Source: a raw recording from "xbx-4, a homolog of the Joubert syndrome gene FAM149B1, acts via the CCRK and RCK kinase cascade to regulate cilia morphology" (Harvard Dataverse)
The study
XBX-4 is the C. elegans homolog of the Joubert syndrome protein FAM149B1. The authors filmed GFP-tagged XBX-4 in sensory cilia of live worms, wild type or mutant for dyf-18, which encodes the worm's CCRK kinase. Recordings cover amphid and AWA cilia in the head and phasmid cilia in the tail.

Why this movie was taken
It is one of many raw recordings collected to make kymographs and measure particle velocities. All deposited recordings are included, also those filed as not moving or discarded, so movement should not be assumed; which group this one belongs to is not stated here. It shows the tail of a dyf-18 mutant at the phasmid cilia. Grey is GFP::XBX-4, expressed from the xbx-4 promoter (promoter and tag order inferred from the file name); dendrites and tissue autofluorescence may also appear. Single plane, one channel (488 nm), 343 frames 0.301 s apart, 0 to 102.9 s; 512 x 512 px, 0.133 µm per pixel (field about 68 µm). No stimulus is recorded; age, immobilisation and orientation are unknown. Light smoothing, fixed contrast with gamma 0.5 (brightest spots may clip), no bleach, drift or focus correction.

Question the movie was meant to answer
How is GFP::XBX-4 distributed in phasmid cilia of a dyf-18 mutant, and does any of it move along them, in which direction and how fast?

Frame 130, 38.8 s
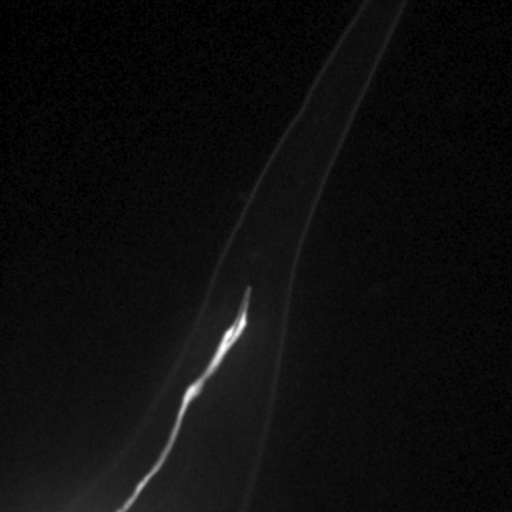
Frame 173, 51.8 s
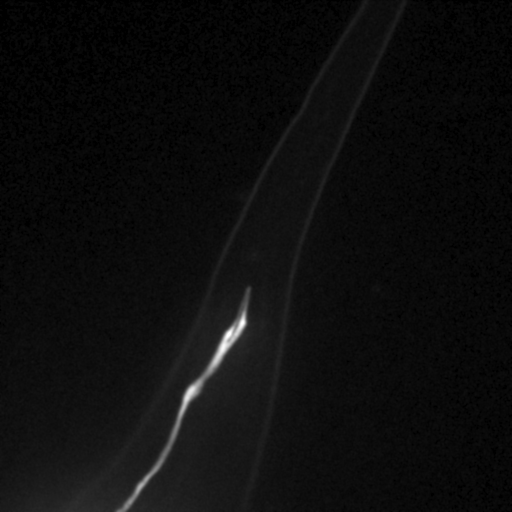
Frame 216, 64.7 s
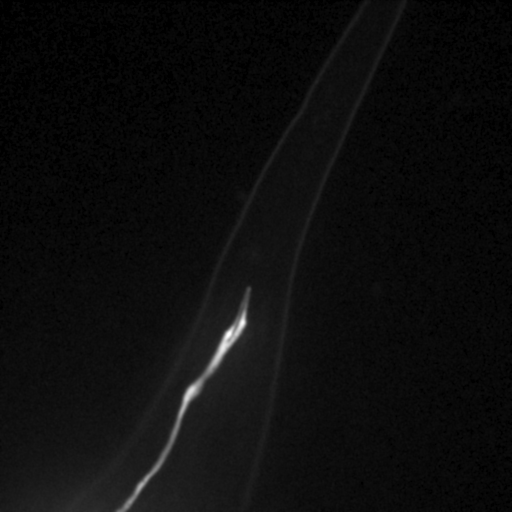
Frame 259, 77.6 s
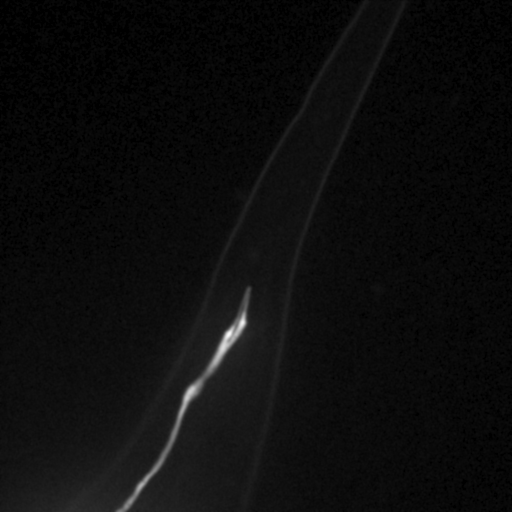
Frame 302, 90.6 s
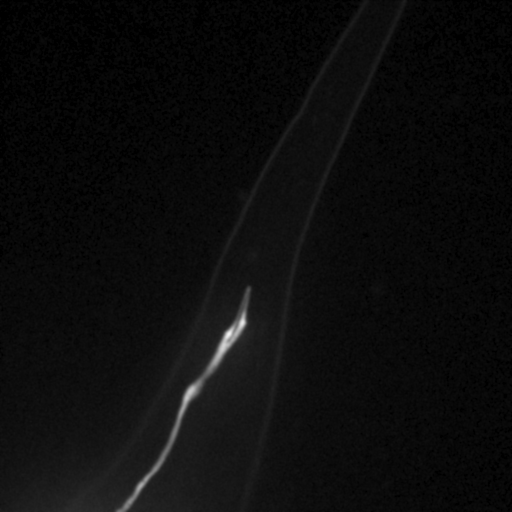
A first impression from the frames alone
GFP::XBX-4 leaves in slow tip-directed packets that accelerate, with no sign of ordinary fast IFT speed. The notes follow three clear packets (about 34 to 50, 62 to 78 and 70 to 93 s) and a few weaker ones. They start at about 0.1 to 0.2 µm/s and reach about 0.2 to 0.4 µm/s in the process. The slow start is expected of kinesin-II crossing the transition zone. The unexplained part is that packets stay slow several micrometres out, where OSM-3-driven trains normally move faster. XBX-4 may ride a kinesin-II-like slow mode, the handover to OSM-3 may be impaired without DYF-18, or XBX-4 may hop on and off trains so that a patch lags behind them. One wild-type recording reportedly shows similar slow streaks, so this may belong to XBX-4 and not to the mutation. The contact sheets alone are too sparse to show the packets; the tracks come from the full-rate notes.

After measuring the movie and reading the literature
Slow XBX-4 packets creep up one cilium
In one of four recordings of worms lacking the cilium-length kinase DYF-18, four bright packets of the Joubert syndrome protein homolog XBX-4 crept towards a cilium tip at first at only about 0.1 to 0.2 micrometres per second, but neither the three other mutant recordings nor two normal ones clearly showed this.

Missing tests first: nothing in this dataset can show which motor carries XBX-4, because there is no IFT or kinesin channel and no marker of the ciliary base. The one test of a dyf-18 effect went against it: packets appear in 1 of 4 mutant movies and 0 of 2 wild-type movies.

The packets themselves are real in this movie. After splitting it at a focus jump near 26 s, the left thin process shows four clear diagonal tracks out of six candidates, running from a distal bulb to the tip. They beat every time-reversed path. Without drawn guides, power at 0.05-0.15 um/s is about 14-fold higher towards the tip than away, and a background line shows no bias. The tracks leave the distal bulb, which I infer to be a ciliary base, and not the lower dilation.

Packets start near 0.1 um/s. In 4 of 4, speed is still 0.11-0.18 um/s at 2.7-3.9 um beyond the bulb peak. Farther out the evidence conflicts. Flicker-free spectra stay at 0.12-0.19 um/s, path fits give 0.33-0.42, and column lags give 1-3 um/s, which I ascribe to flicker without proof. A forward signal at 0.4-0.8 um/s exists in the distal half. None exists at 0.8-1.6, but trains of 5% contrast could be missed.

A slow start is expected: kinesin-II crosses the transition zone of these neurons at 0.1-0.35 um/s and speeds up after about 1 um (PMC11043347). Only the long persistence is unusual. Slow trains, hopping between trains, and one poorly conditioned worm remain open.

Could processing have produced it? Drift is 0.35 px or less, and smoothing, gamma and baseline division cannot make one-way tracks. Single-plane projection could distort speed near the bulb. Sampling across overlapping strands prevents assigning the outer packets to one cilium. In wild-type 212 the same measure gave a backward slow excess (-2.98, sd 0.87), so it can respond to other changes in motion-aligned stacks.

The other movies are not merely insensitive: injected 10% packets were found in dyf-18 163 and 164 and in both wild-type movies; 162 was not tested this way. Wild-type 212 has one of four streaks narrowly above its null.

The authors deposited kymographs and velocities for this genotype, but the paper could not be opened. Altered kinesin-2 motility in these kinase mutants is the titled claim of earlier work (not opened). I score this as a well-resolved single case of a known kind.

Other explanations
(a) XBX-4 hopping on and off trains so that a patch lags them: single kinesin-II motors do so and read slow. Not separable from slow trains in one colour. About 0.2.
(b) One unhealthy, cold, anaesthetised or photodamaged worm with slowed IFT: conditions unknown, explains non-repetition, untested. About 0.2.
(c) Foreshortening, the strand rising in z near the bulb: single plane, z not recorded. Could mimic the early acceleration, but a 3-fold effect needs about 70 degrees of tilt and the strand stays in focus. About 0.05 as main cause.
(d) Diffusive waves from the base into a closed tip: at about 20 s per packet 0.2 um/s implies D of about 0.06 um2/s and decay within about 0.6 um, whereas packets 2 and 3 are followed over 2 to 4 um with contrast largely kept. Unlikely; packet 1 does fade (0.195 to 0.032 ratio).
(e) Drift, focus jump, bleaching: drift small, jump split out, background clean. About 0.02. The directional measure itself gave a false-looking backward excess in wild-type 212, so it is not artefact-proof in less stable movies.

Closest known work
NEAREST OPENED: PMC11043347 (passages read): same PHA/PHB cilia; single kinesin-II molecules rise from about 0.1 to 0.35 um/s across the transition zone, then substantially after about 1 um. Same slow start. Left as new: XBX-4 as the protein, visible packets, and a slow phase lasting to about 3 um, in one cilium.
PMC8692433 (source paper): could not be opened; same reporter and mutant, velocities in the deposit per the record.
PMC11970479 (passages read): IFT-A, IFT-B and BBSome reach about 0.4 um/s within 0.6 um and rise steeply after 1.1 um; ours are slower for longer.
PMC9454703 (passages read): review; kinesin-II about 0.5, OSM-3 about 1.3 um/s in C. elegans; cites Burghoorn 2007 and Yi 2018 by title on kinesin-2 in these kinase mutants; those two were not opened.
PMC9391949 (read): dyf-18 elongates cilia; XBX-4 regulates DYF-18; no transport data.
PMC13126320 (passages read): xbx-4 behaviour only in the passages seen.
PMC11217292 (passages read): DYF-5 and hyperactive OSM-3; no XBX-4 seen.
PMC3854969 (passages read): another Joubert protein, ARL-13, with moving particles in young larval cilia.
PMC3555793 (read): mammalian RCK knockdown and IFT speed in cell lines.

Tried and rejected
Greedy ridge tracking failed and was replaced by guided dynamic-programming paths, whose stepwise local speeds are noisy. Column cross-correlation beyond 4 um gave 1-3 um/s, which I set aside as flicker in favour of common-mode-free Fourier power; this choice favours my reading. Shear-sum spectra without common-mode removal peaked at the fastest speed in nearly all other-movie windows and were not used. The original papers on dyf-5 and dyf-18 IFT speeds were not found or not open. At the final check no tool calls were left, so nothing missing could be run.

